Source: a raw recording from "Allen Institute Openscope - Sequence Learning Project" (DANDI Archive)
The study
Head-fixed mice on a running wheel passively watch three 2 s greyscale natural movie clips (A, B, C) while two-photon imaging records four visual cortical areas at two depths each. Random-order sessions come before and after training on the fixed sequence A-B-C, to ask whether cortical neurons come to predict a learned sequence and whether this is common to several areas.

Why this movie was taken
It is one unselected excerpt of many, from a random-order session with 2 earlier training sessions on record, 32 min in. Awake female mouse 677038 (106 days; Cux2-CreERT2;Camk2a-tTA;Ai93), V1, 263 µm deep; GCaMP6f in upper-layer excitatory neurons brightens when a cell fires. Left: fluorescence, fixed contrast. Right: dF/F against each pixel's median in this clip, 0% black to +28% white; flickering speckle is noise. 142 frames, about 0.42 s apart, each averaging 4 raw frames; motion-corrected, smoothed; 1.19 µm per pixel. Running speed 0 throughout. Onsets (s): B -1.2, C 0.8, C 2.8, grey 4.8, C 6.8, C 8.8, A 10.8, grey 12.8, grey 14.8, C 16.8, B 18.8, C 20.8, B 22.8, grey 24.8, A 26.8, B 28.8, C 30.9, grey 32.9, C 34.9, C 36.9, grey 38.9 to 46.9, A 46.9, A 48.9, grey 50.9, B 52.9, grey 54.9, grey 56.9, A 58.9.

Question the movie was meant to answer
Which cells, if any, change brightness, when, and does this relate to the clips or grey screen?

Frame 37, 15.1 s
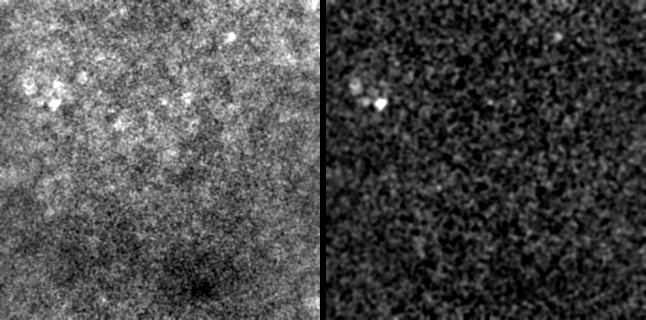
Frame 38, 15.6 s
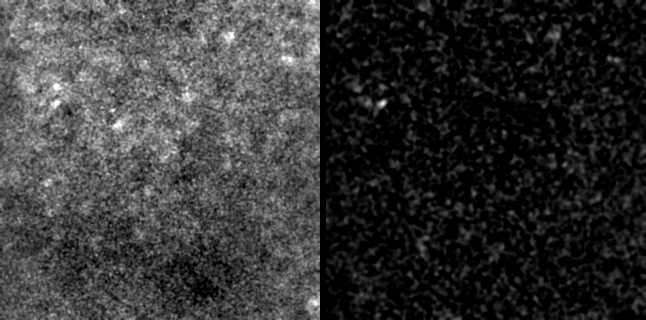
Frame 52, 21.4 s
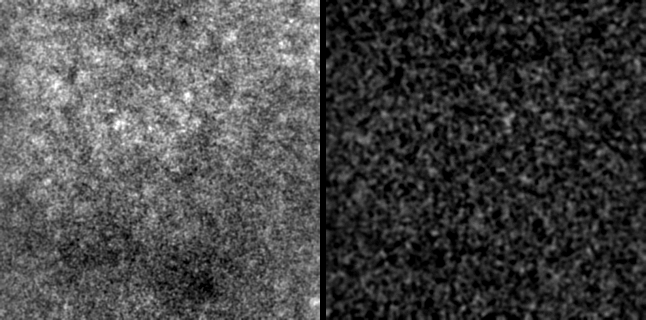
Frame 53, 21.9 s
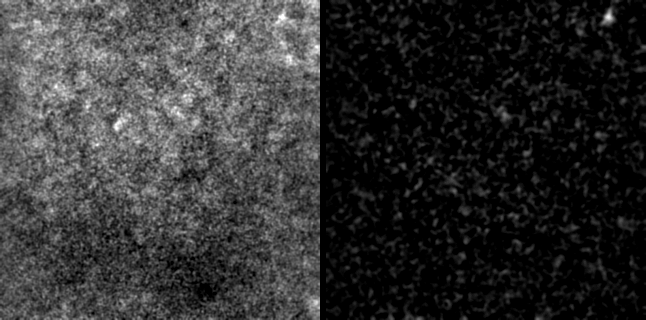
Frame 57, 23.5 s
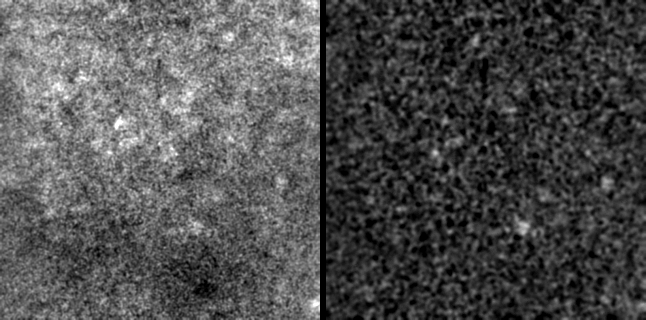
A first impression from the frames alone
Firing in grey may line up with moments when a clip could have started but did not. Frames: three of the clearest grey events fall soon after a nominal 2 s slot boundary at which grey simply continued. The cluster and a field-wide background flash are at 15.1 s, 0.3 s after the 14.8 s slot. The pair is at 57.2 s, 0.3 s after the 56.9 s slot. The cell right of centre is weak at 45.4 s and peaks at 45.8 s, 0.5-0.9 s after what would be the 44.9 s slot. The 15.1 and 57.2 s events are both about 2.3 s after grey began. Inference: a 2 s presentation rhythm, to which the mouse has been exposed for half an hour, could produce an internally timed or omission-like response; a fixed-latency rebound or an unlogged screen change is also possible. Against it: the cluster was already rising at 14.3 s, before the slot; the probable 40.9 and 42.9 s boundaries drew no clear response, apart from a weak central patch at 41.6 s; and five boundaries are very few.

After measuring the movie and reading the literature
Grey-screen firing: timing to clip slots not shown
A few nerve cells in a resting mouse's visual cortex really do fire while the screen stays grey, but with only five moments at which a clip could have started, most tests find no link to those moments and ordinary spontaneous firing is the simplest account.

What could not be tested comes first: no photodiode trace was available, the excerpt has only five grey-to-grey boundaries, and the one untrained session of this mouse has none. Cause is therefore untested.

The mouse sits still while 2 s clips and grey periods follow in random order. The first reader saw three bursts in grey soon after a moment when a clip could have begun but did not.

The firing is real in 3 of 3 named places: soma-sized, well above noise, not motion or repeated frames. The cluster's main cell is already active at 14.3 s, half a second before the boundary it is said to follow; two neighbours join at 15.1 s together with a 4.5% field-wide brightening.

The timing claim is mostly not borne out. In the first second after the five boundaries there were 8 onsets in 11 frames, against 21 in 39 other grey frames (p=0.36). Four of 5 boundaries had an onset in that second, but 3.6 would by chance. The last second of the slots was as active. Pooled with three other movies, ten boundaries, nothing remains (p=0.92), although one busy running mouse dominates that pool. No cell was active in two of the five slots, and the background step is the same as at random grey times (p=0.41).

Some results go the other way. Two or more cells started together within 0.5 s at 3 of 5 boundaries, where 0.8 is expected (p=0.02), and onset rate rises at boundaries about as much as at clip onsets (0.43 and 0.48 per frame). These were the best of many windows, uncorrected, and rest on the events that raised the idea. In the other movies the same happened at 1 of 5 boundaries, in the busiest recording.

Timing can be seen in these data: patterns repeat at equal clip phase in 12 of 15 movie-clip combinations, but not at the five grey-to-grey slots (p=0.23). Power is modest: clip B in this movie also fails (p=0.13). Averaging four raw frames (0.42 s) blurs latency and can make spikes look simultaneous.

Ordinary spontaneous firing, some perhaps following the previous clip, is the simplest account (inference, about 80%). Spontaneous coactive groups on a blank screen are known (PMC8376248). Responses to an omitted element are reported in layer 2/3 of V1 after fixed-sequence training (PMC10849505), whereas another study found ramping without time-locking in visual cortex (PMC12094227). A timed response to continuing grey in a random stream would be new, but is not shown here. The record reports nothing on it and no paper was found.

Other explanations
(a) Internally timed or omission-like response: about 6%. For: co-onsets at 3 of 5 boundaries within 0.5 s (p=0.02 uncorrected). Against: same excess absent in other movies, 2 of 5 boundaries nearly silent, cluster early, no recurring cell; grey is one of the random options, so a second grey is not a reliably violated expectation (inference). (b) Rebound or off-response timed from the start of grey or end of clip: about 8%. For: 15.1 and 57.2 s are both about 2.3 s into grey; activity patterns repeat with time in grey just after a clip in 3 of 5 movies, though not in the main one (p=0.18). Against: nothing within 0.5 s of 40.9 s in the third run; different cells. (c) Unlogged screen change or light at the boundary: about 4%; no photodiode trace, so not testable. For: frame 37 is 4.5% brighter everywhere. Against: frame 137 is not brighter (0 to +0.6%); somata remain after the flash is removed. (d) Motion, repeated frames, display scaling: about 2%.

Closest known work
PMC10849505 (passages read), nearest to the proposed idea: L2/3 mouse V1, increased activity when an expected element is omitted after fixed-sequence training, and temporally specific activity in grey between sequences. Same area, layer, method; differs in trained fixed timing, held-over stimulus and many trials. PMC8376248 (passages read), nearest to the favoured account: spontaneous coactive groups in L2/3 visual cortex on a static blank screen. PMC12094227 (passages read): ramping, not time-locked, firing at omitted images in mouse visual cortex. PMC11787536 (passages read): omission signals in VIP and excitatory cells in a task with a regular rhythm. Left as new if true: a timed response to continuing grey within a random stream; not shown here.

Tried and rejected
First detector script returned nothing, rewritten. The first same-phase test gave p=0.013 at grey-to-grey slots and significance nearly everywhere; it rolled phases and included frames bordering clips. Repeated on whole-slot frames with phase permutation: p=0.18 and 0.23, and the clips were rerun identically (12 of 15 pass; main B, rec_16014798 A and C fail). An apparent late-slot excess (18 onsets) is mostly frames 41 and 112, at or straddling the next clip. Frame times may mark start or centre of the average; shifting 0.21 s changes main half-second counts from 7,1,3,18 to 6,5,3,8, so the 0-1 s count then rises from 8 to 11, not retested. DATA HANDLING: averaging 4 raw frames (0.42 s) blurs latency and can make separate spikes look simultaneous, which weakens any 0.3 s latency; it would not create the somata. The excerpt limits N to 5 boundaries. The median baseline is one fixed value per pixel and cannot create phase-locking. Single plane, no projection.

